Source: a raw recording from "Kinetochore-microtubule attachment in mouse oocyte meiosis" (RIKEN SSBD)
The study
The authors ask how the stability of kinetochore-microtubule attachments is regulated in space and time during meiosis I in mouse oocytes, looking at the Aurora B/C kinases and the PP2A-B56 phosphatase.

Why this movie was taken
It is one of a set of live recordings of oocytes expressing different fusions; nobody chose it for what it shows. This oocyte expresses mNeonGreen-Nsl1, PP2A-B56ε-mNeonGreen or PP2A-B56ε-mNeonGreen-Nsl1; which one is not recorded (the file name mentions only the first and third). Nsl1 is generally known as a kinetochore protein, so fusing B56ε to it is presumably meant to place the phosphatase there. Left panel: confocal fluorescence, maximum projection of 17 planes 1.5 µm apart; green is the fusion, magenta is H2B-mCherry (chromosomes). Right panel: transmitted light, middle plane only. Field 30 µm; 60 frames about 15.1 min apart, 0 to 891.3 min. The stage at the first frame is not recorded, and no drug is mentioned. Projection hides depth; contrast is fixed per channel, images are smoothed (gamma 0.8), and bleaching is uncorrected. Whole-field jumps are probably microscope re-centring.

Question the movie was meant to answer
With this fusion expressed, how do the chromosomes and the green signal behave over time in the oocyte?

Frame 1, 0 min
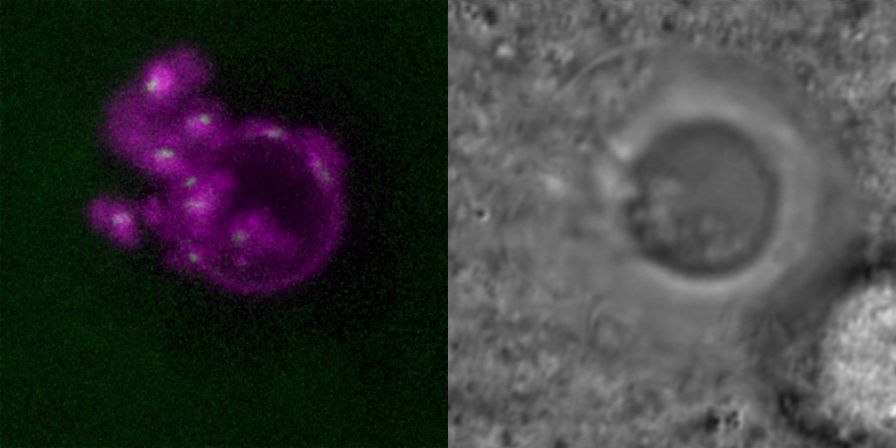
This is a fully grown mouse oocyte still in prophase I, with its nucleus (the germinal vesicle) intact. A smooth, granule-free nucleus surrounds one large spherical nucleolus, part of the nuclear boundary shows as a thin arc, and the diffuse fusion signal is weaker over the nucleus than in the cytoplasm, as expected if the envelope still separates the two. H2B-mCherry marks chromatin wrapped around the nucleolus, with further masses extending to one side. This resembles the "surrounded nucleolus" arrangement, typical of oocytes competent to resume meiosis. The chromosomes are not yet separate, compact bodies.

The fusion already forms about ten spots, mostly within the brightest chromatin. These are probably clustered centromeres, since a mouse oocyte carries 20 bivalents and its centromeres gather in chromocentres. Such early focal binding would fit an Nsl1-containing fusion, as Nsl1 belongs to the Mis12 complex at the kinetochore base, but it does not identify the construct.

Normally, envelope breakdown releases condensing bivalents to an acentrosomal spindle. Aurora B/C destabilises kinetochore-microtubule attachments, allowing correction, while PP2A-B56 opposes it and stabilises them. Homologues then separate and a polar body forms. The experiment probes whether phosphatase placed at kinetochores alters this balance; if this oocyte expresses only mNeonGreen-Nsl1, it is instead a control.

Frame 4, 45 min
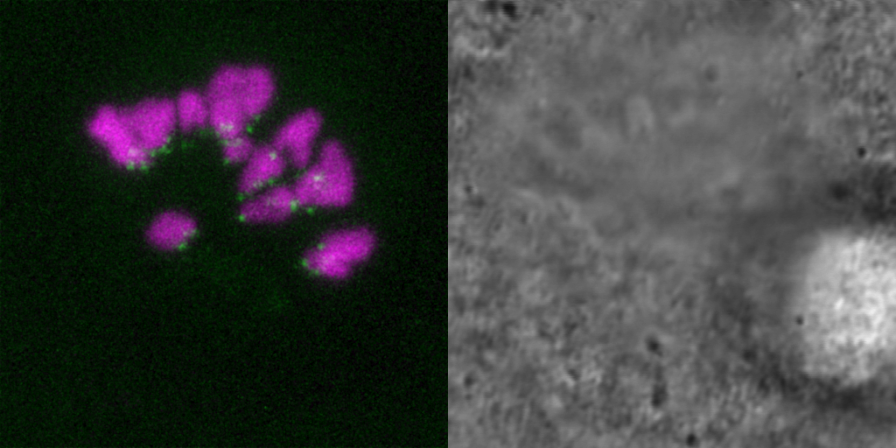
The oocyte has resumed meiosis and is in early prometaphase I. Within the first 15 minutes the nuclear envelope broke down: the nucleolus and nuclear boundary disappeared, the fusion's nuclear-cytoplasmic contrast was lost, and the chromatin drew together into one mass. CDK1 activation normally drives these steps. The mass then split along its lower edge by 30 minutes, and by 45 minutes condensed bodies are spread around a chromatin-free space. There are about ten, so some probably still hold several of the 20 bivalents.

The fusion's spots have resolved into many smaller puncta, as expected when clustered centromeres disperse into individual kinetochores, which supports the earlier reading. Most puncta line the edges facing this space, with arms pointing outward. Kinetochores are therefore probably drawn toward a microtubule mass assembling there, as known in mouse oocytes, but microtubules are unlabelled. This inward orientation does not show stable end-on attachment, and the construct remains unidentified.

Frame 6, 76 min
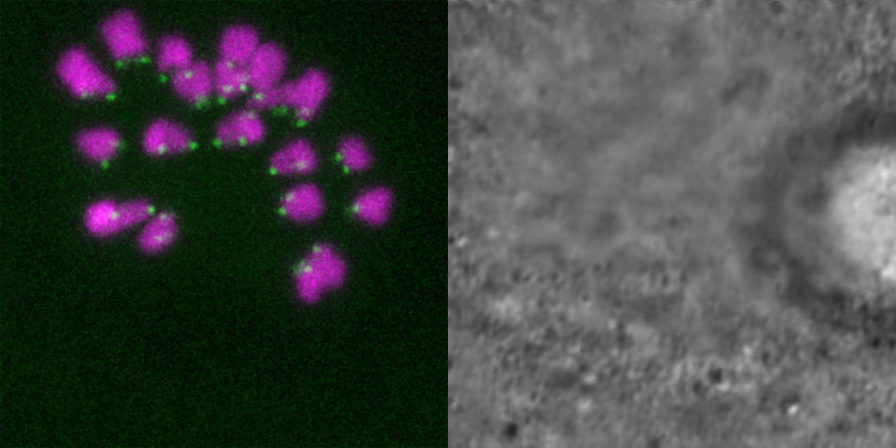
Prometaphase I continues as the chromatin masses resolve into individual bivalents, mostly by 60 min. About 17 to 19 bodies can now be told apart, close to the expected 20, with the rest probably hidden by overlap in the projection. Continued condensation and loss of contacts between neighbouring centromeres probably drive this.

The bivalents also spread outward, widening the set from roughly 19 to 22 µm around a larger chromatin-free space. A growing microtubule mass pushing them apart would explain this. The smooth, granule-poor cytoplasm around them is compatible but could be left over from the nucleus.

Many bodies now show two fusion puncta, presumably one per homologue, with each pair of sister kinetochores blurred together. On most, both puncta sit on the side facing the space, so these bivalents are not yet bi-oriented. One elongated body has a punctum at its tip, but two overlapping bivalents could look the same. No metaphase plate has formed, and nothing yet distinguishes the construct.

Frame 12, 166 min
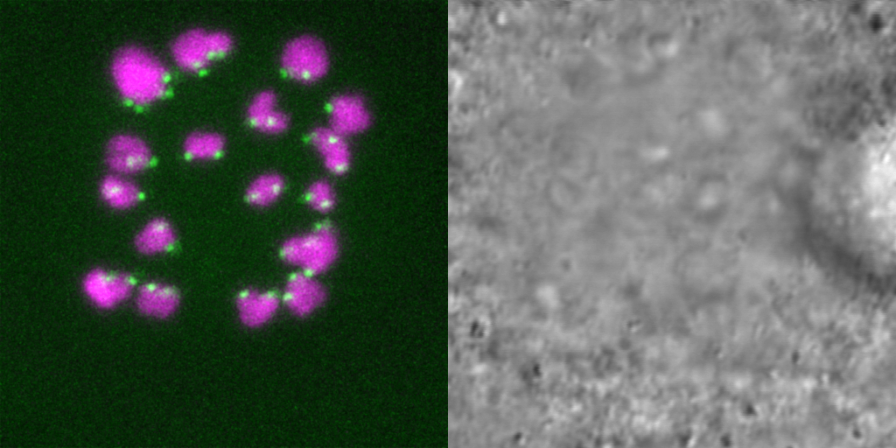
The oocyte remains in prometaphase I, and its bivalents redistribute from an uneven arc into a more even, roughly ring-like set around the chromatin-free space. The crowded upper cluster thins mainly between 121 and 151 min. The set stays about 21-22 µm across until 151 min, then is about 19-20 µm at 166 min. This resembles the prometaphase belt known from mouse oocytes, where bivalents slide over the surface of the microtubule mass before bi-orienting. The smooth cytoplasm persists more than two hours after envelope breakdown, so a spindle zone now fits it better than nuclear residue.

Most fusion puncta still face inward, so attachments are probably largely lateral or unstable. One bivalent inside the ring stretched by 136 min, with puncta at opposite ends, but was shorter by 166 min. It probably came under tension that then eased, although tilting in the projection could look similar. No plate has formed; nothing yet indicates prematurely stabilised attachments or identifies the construct.

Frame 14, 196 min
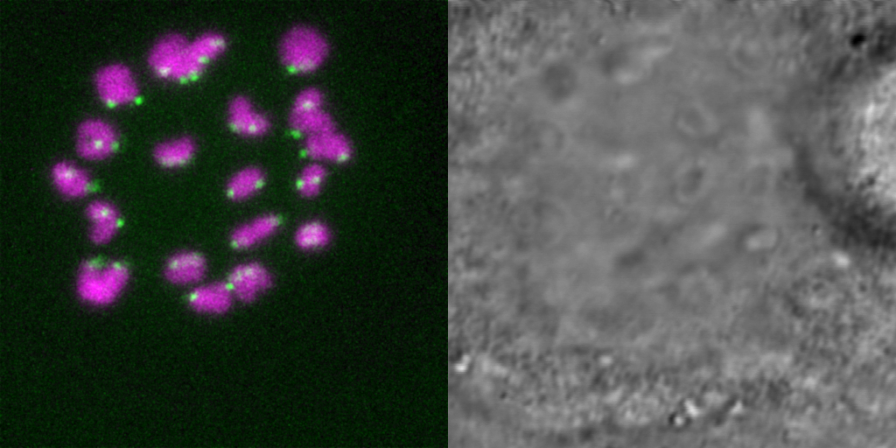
The oocyte is still in prometaphase I, and one more bivalent now seems to come under tension across its homologues. It emerges from the crowded side of the ring by 181 min with a fusion punctum at each end. By 196 min it lies further inward and has lengthened, its puncta moving from about 2.5 to 3.4 µm apart. Microtubules pulling the homologues in opposite directions would explain this, although turning flat in the projection could contribute. A shorter inner bivalent lies nearly parallel to it, again with puncta at both ends, so a common spindle axis may be emerging, but two bivalents are weak evidence.

The large upper mass also splits by 196 min, freeing a single bivalent with two puncta. Most bivalents stay on the periphery with puncta facing inward. The set remains about 19-20 µm across, so the earlier narrowing has not continued. Stable bi-orientation therefore appears limited at best, and no plate has formed.

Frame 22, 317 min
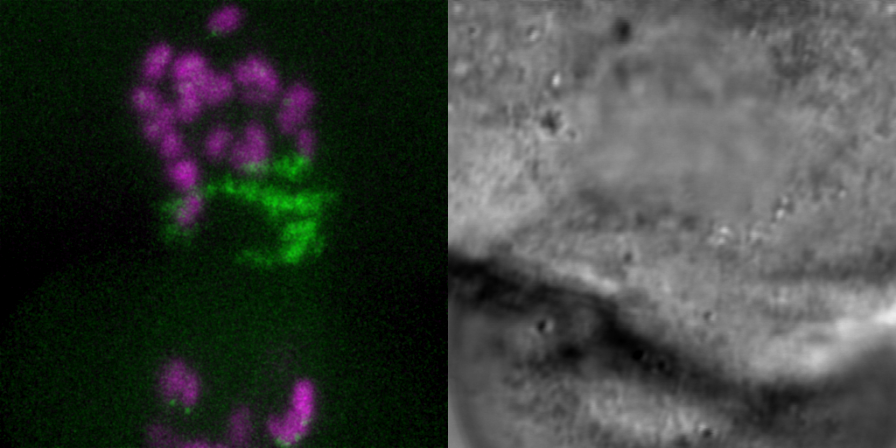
The oocyte entered anaphase I early, from a loose, skewed alignment rather than a tight metaphase plate. From 227 min the bivalents draw together, the set shrinking from about 23 to 18 µm at its widest. By 287 min all but one lie in a band about 17 by 12 µm, many stretched roughly parallel with fusion puncta at opposite ends. The set also nears the cortex, its centre going from at least 22 µm from the cell edge at 196 min to about 18 µm.

By 302 min many more, smaller bodies have appeared, mostly with one punctum each, so most homologues have probably separated along the axis the stretched bivalents shared, and the nearby cell surface bulges. By 317 min two groups lie apart, with one chromosome trailing and an indentation beside the gap. The lower group is cut off, so equal segregation cannot be judged.

Anaphase came 4.5-5 hours after envelope breakdown. Three other oocytes of this set, their constructs also unrecorded, took about 6-7.5 hours and first formed plates of strongly stretched bivalents. Prematurely stabilised attachments, or PP2A-B56 silencing the checkpoint, could explain the difference.

Kinetochore puncta faded as fusion appeared in bright strands between the groups, faintly by 302 min. They probably mark the central spindle. B56 binds KIF4A, which acts there in anaphase (PMC12357305), and the other three oocytes lack comparable strands, so a B56ε-containing fusion now seems likelier, though unproven.

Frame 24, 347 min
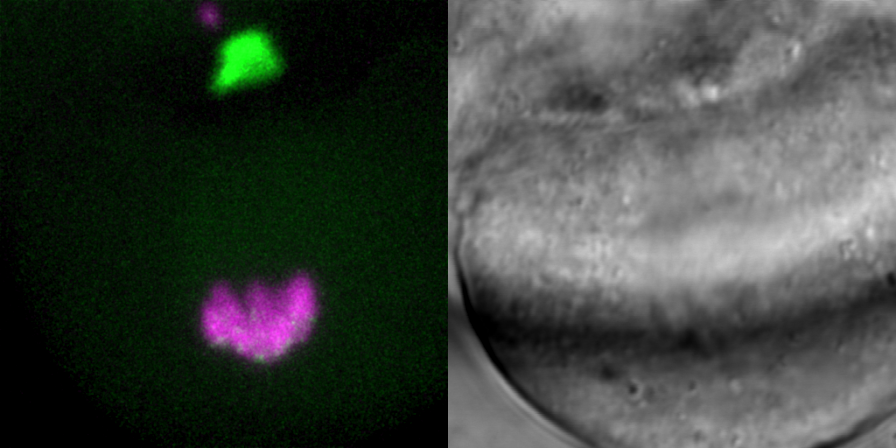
The oocyte passes through late anaphase I, and cytokinesis appears to gather its central spindle into a midbody-like structure. The fusion's separate strands become one compact mass by 332 min, which is brighter at 347 min and about 4-5 µm across. Furrow constriction bundling the midzone microtubules would explain this, strengthening the central-spindle reading and fitting B56ε, though abscission and the construct remain unproven.

The lower chromosomes draw into a compact cup, with puncta along its outer edge and arms trailing toward the midzone. This is what kinetochore-led poleward movement would leave. The puncta dim by 347 min but persist, so kinetochore binding was not simply lost.

The upper group overlaps the fusion mass at 332 min, then lies mostly beyond the field with one chromosome visible, so it has moved away from the mass. Equal segregation still cannot be judged. The lower cell, probably the forming polar body, spans most of the 30 µm field. Other oocytes of this set make polar bodies of similar breadth, so its size alone does not show that asymmetric division failed.

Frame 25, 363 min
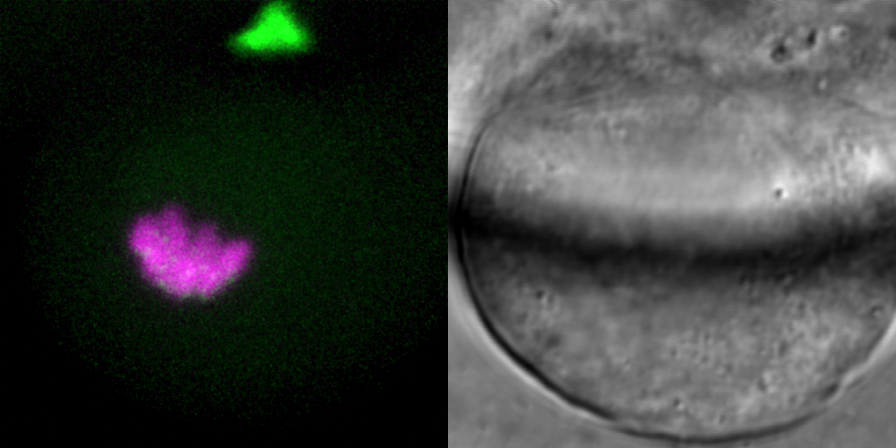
The oocyte is finishing cytokinesis, and the lower cell now looks like a nearly complete polar body. The arc of its upper edge is now clearer, and its bottom edge has come into view, so it can be sized at about 30 µm wide. That is far less than half of a mouse oocyte (about 75-80 µm across), which favours a polar body over near-equal division. Polar bodies of other oocytes in this set are about as wide, so this one is not clearly abnormal.

The fusion mass stays bright at or beyond that upper edge, supporting a midbody-like structure, but the field cuts it off. Abscission cannot be judged, and the other chromosome group is no longer visible.

The polar-body chromosomes shift about 5 µm sideways relative to the cell outline, more than re-centring explains. Their cup still opens roughly toward the mass, so probably the loosening spindle half swings or the cell rotates. They stay condensed with faint puncta along the outer side, so no decondensation has begun.

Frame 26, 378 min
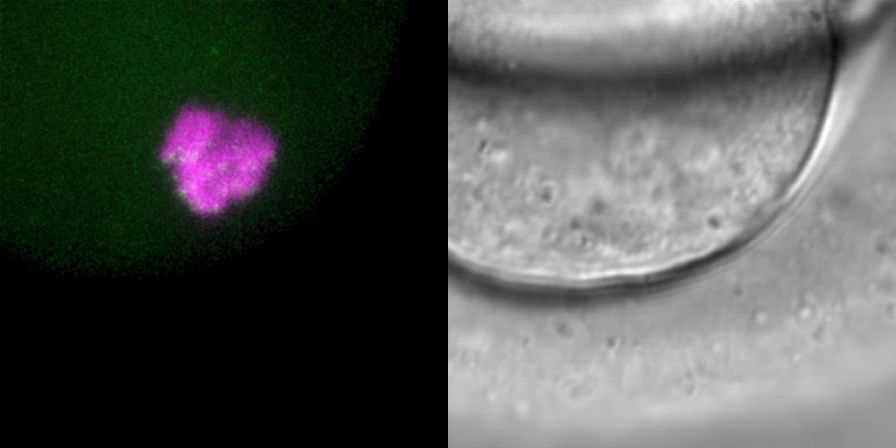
The polar-body chromosomes are drawing into a more compact clump, as expected in telophase I when spindle microtubules shorten or come apart and separate chromosomes collapse together. The open cup, about 8 by 6 µm, has become a heart-shaped mass about 7.5 µm each way with only a narrow notch, although a change in viewing angle could contribute. It stays dense, with no sign of decondensation. Faint fusion puncta persist, mostly along one side, so some kinetochore binding remains.

Relative to the cell outline, the chromosomes have moved roughly 10 µm sideways and nearer the cortex. A loosely held spindle half or rotation of the whole cell would both explain this.

The cell's curvature now suggests a width of up to about 35 µm; the cell may be flattening against the oocyte, so this need not mean a larger volume. The midbody-like mass lies outside the re-centred field, so its absence does not show abscission. The diffuse fusion signal looks about twice as bright, but a shifted focal depth may explain that.

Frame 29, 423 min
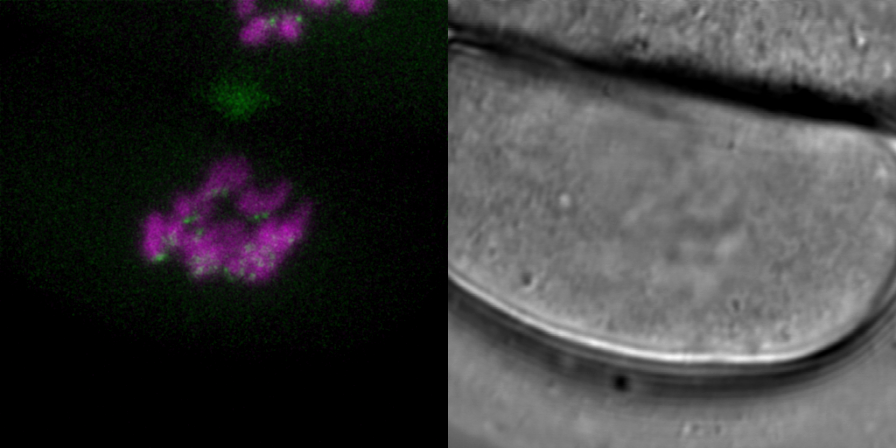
The chromosomes left in the polar body separate from one another again instead of building a nucleus. The clump stays tight until 393 min, opens gaps by 408 min, and by 423 min is a looser set about 11-12 by 9 µm around a chromatin-free space, with single bodies and free arms visible. This resembles entry into meiosis II, when CDK1 activity rises again and microtubules regrow between still-condensed chromosomes; the cause is a guess here, and a changed viewing angle could add to it.

Fusion puncta sharpen and multiply from 408 min, several as close pairs about 0.5-1 µm apart. They are probably sister kinetochores becoming individually visible, as expected after meiosis I.

The other chromosome group is back in view across the cell boundary, also condensed and bearing puncta. The fusion mass lies at that boundary between the two sets, now soft-edged and about 4 µm wide, which supports a midbody. Its persistence leaves abscission undecided, and the cut-off upper group still prevents judging segregation.

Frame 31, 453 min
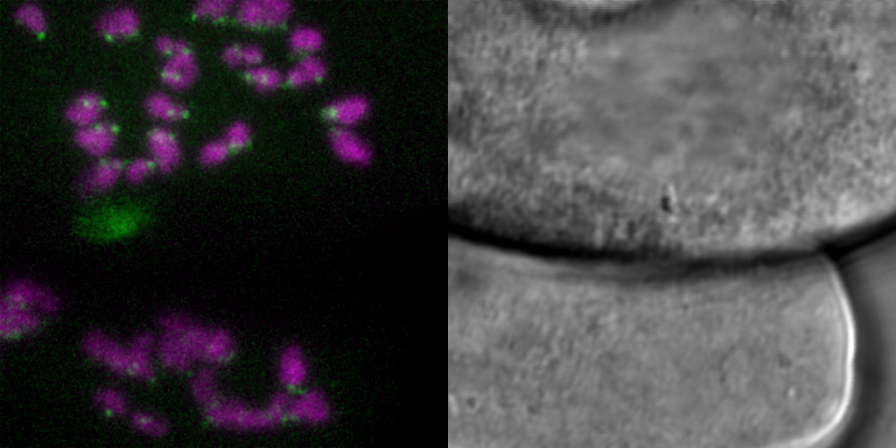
Both the oocyte and its polar body now look like prometaphase II, which strengthens the earlier reading: the chromosomes pass from meiosis I without decondensing. Re-centring brings much of the oocyte's set into view, about 20 condensed bodies spread over roughly 24 µm. Many carry a close pair of fusion puncta, so these are probably dyads whose sister centromeres are still joined. Along much of the set the puncta face a chromatin-free centre, which coincides with granule-poor cytoplasm in transmitted light. As in meiosis I, a microtubule mass probably assembles there and draws kinetochores inward. No metaphase II plate has formed.

The polar-body chromosomes scatter mostly by 438 min, from about 12 to at least 22 µm. This matching behaviour suggests both cells respond to CDK1 reactivation. Polar-body chromosomes in other oocytes of this set also loosen into rings or chains, so this is probably not peculiar to this oocyte.

The oocyte count fits the 20 expected, but overlap and the cut-off top leave equal segregation unproven. The midbody-like fusion mass persists at the boundary, so abscission remains undecided.

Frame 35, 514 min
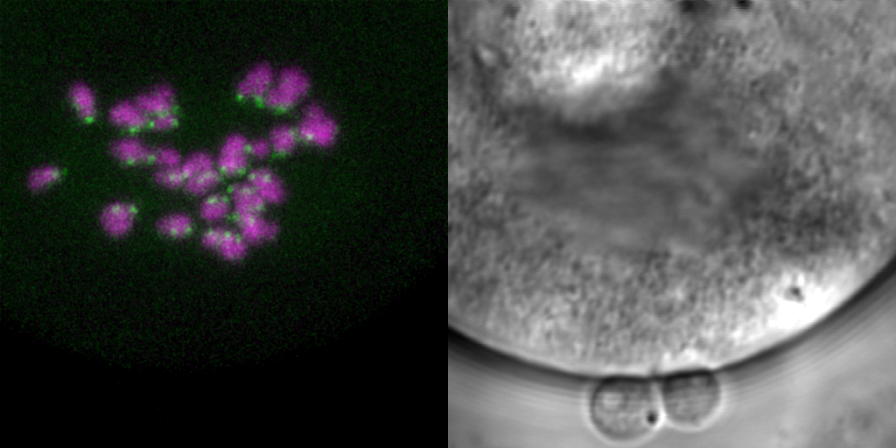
The oocyte stays in prometaphase II, with its chromosomes still failing to form a plate. The whole set has been in view since 468 min, when it was a ring about 23 µm wide, and it then settles at about 20-21 by 13 µm. It becomes more crowded through the middle by 514 min. Roughly 20-23 condensed bodies can be told apart, so segregation was near equal, but overlap could hide an error of a few chromosomes. Many close puncta pairs remain, so sister centromeres are probably still joined.

The granule-poor zone amid the chromosomes now shows faint streaks running roughly parallel to the nearby oocyte surface. They may be microtubule bundles of an elongating spindle, though microtubules are unlabelled.

The midbody-like fusion mass, still bright at 468 min, is gone by 483 min. Midbody disassembly or abscission could explain this, but the polar body leaves the imaged depth by 514 min, so a shift in depth could too. Two chromatin-free vesicles, about 4-5 µm wide, touch the oocyte surface; they may be cell fragments.

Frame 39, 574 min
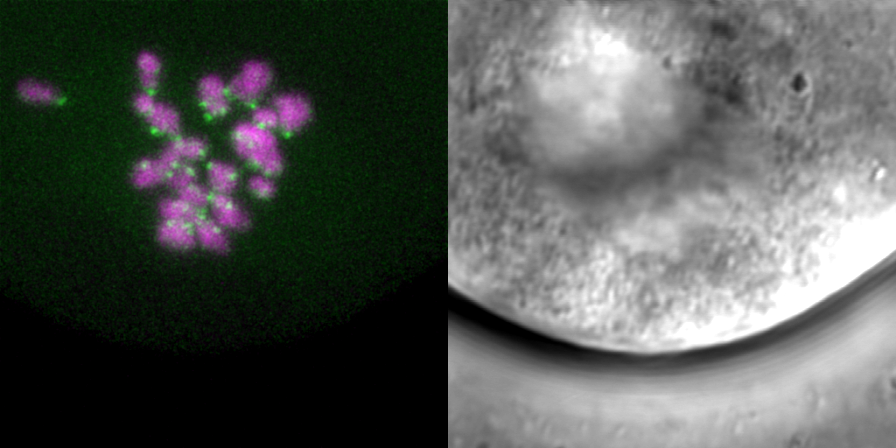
The oocyte remains in prometaphase II, with its chromosomes closer together but still not forming a plate. Leaving out one outlier, the set narrows from about 18 to 12 µm while its other dimension stays near 13 µm. Kinetochores drawn toward a compacting spindle could do this, although a turn of the set could contribute. A refractile droplet resembling one present since prophase now lies over part of the chromosome region. Similar bodies sit in other oocytes of this set, so it is probably injection oil; it may crowd the spindle and makes the granule-poor streaks hard to follow.

One chromosome is left about 5 µm away, its fusion punctum facing the others. It probably has poor microtubule contact or is held near one pole. Close puncta pairs persist elsewhere and no group moves apart, so anaphase II has not begun.

The fusion also begins to coat the chromosomes: away from the puncta, its signal on chromatin rises by roughly half or more from 514 min, while H2B-mCherry changes little. Recruitment to chromosome-bound partners is one guess. Faint fusion haze among the upper chromosomes at 544-559 min is largely gone by 574 min; the midbody remnant crossing the projection is one possibility.

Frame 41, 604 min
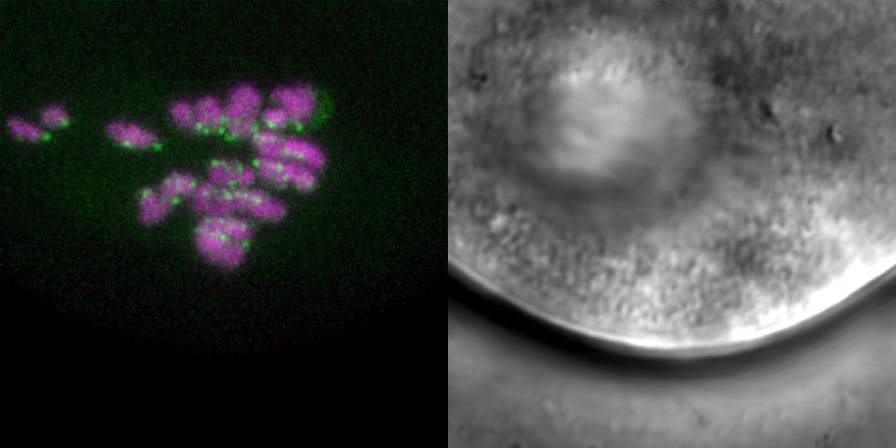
The oocyte remains in prometaphase II, and its chromosomes spread again rather than tightening into a plate. The main set is still about 12 µm each way, so the narrowing has stalled. By 604 min one more condensed body lies between it and the outlier, its fusion puncta facing the set. A second small body appears beside the outlier from 589 min. It could be a chromosome entering the imaged depth or a prematurely separated chromatid, and puncta this small cannot decide.

Inside the set, several elongated chromosomes now lie roughly parallel, and the upper ones form a row with puncta facing a narrow chromatin-free gap. Microtubule bundles running through the gap would align them this way, probably through lateral contacts, though a turn of the set could contribute. Close puncta pairs persist and the whole set has not split into two groups, so anaphase II has not begun.

Fusion haze returns beside the upper chromosomes at 589 min and weakens by 604 min. A drifting midbody remnant remains possible, so the earlier fading need not have meant disassembly.

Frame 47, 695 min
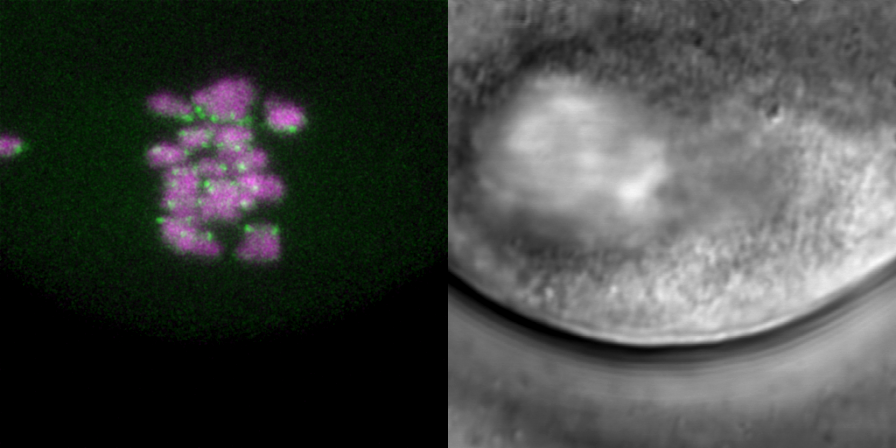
The oocyte remains in prometaphase II, but its chromosomes now congress into a loose band, the nearest approach yet to a metaphase plate. Between 619 and 650 min two outlying bodies join the main set, one covering about 4 µm in 15 minutes, as expected if microtubules or motors capture and carry them. By 680-695 min the core of the band is about 8 µm thick and 12 µm long, still too thick for a tight plate. A turning spindle could also narrow it.

The band crosses the direction of the earlier streaks, and granule-poor cytoplasm extends to one side of it. A spindle lying parallel to the surface would fit both, although the oocyte's refractile droplet obscures the other side.

One chromosome stays about 9 µm away, its fusion punctum facing the band. Another moves out by 665 min and partly back by 695 min, so attachments probably still turn over. Close puncta pairs persist, with no anaphase II.

Fusion away from the puncta keeps building up on the chromatin, to about twice its level at 514 min, so whole chromosomes are now outlined. The haze separates from the chromosomes by 634 min and then disappears, which fits a drifting remnant.

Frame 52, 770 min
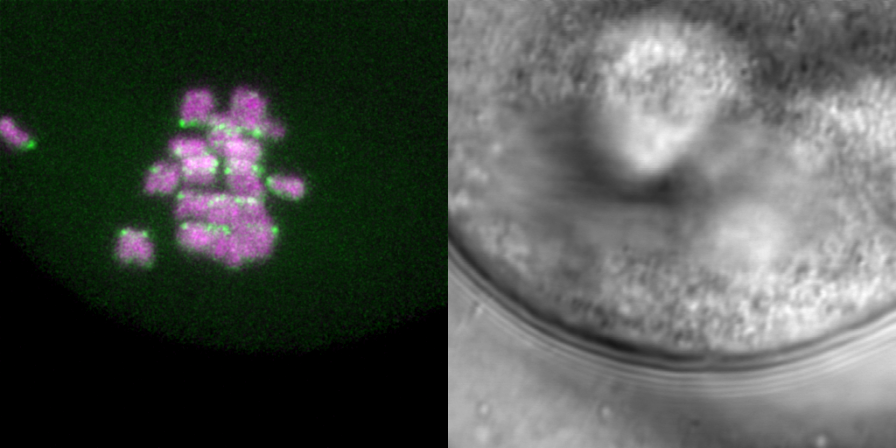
The oocyte now comes closest to metaphase II: its chromosomes organise around what looks like a bipolar spindle, though several remain unaligned. The set loosens to about 10-11 µm wide by 740 min and tilts, then by 770 min its core is about 7 µm thick and 12 µm long. A rolling spindle seen edge-on again would explain much of this, so true compaction is uncertain.

Fusion puncta now line up in rows across the band, parallel to fine streaks in granule-poor cytoplasm beside it. This strengthens the case for microtubule bundles and a spindle lying across the band. Some puncta pairs sit at opposite sides of the band, suggesting bi-orientation, but others share one face. Between the puncta, the fusion coat on the chromatin is about a third stronger than at 695 min, so recruitment to the chromosomes seems to continue beyond the kinetochores.

The outlier lies near the far end of the streaks, its punctum facing the band, which favours a chromosome stranded near a pole. Another body has separated by about 3 µm, so attachments probably still turn over. A narrow gap splits the upper band, but puncta face into it, unlike anaphase II.

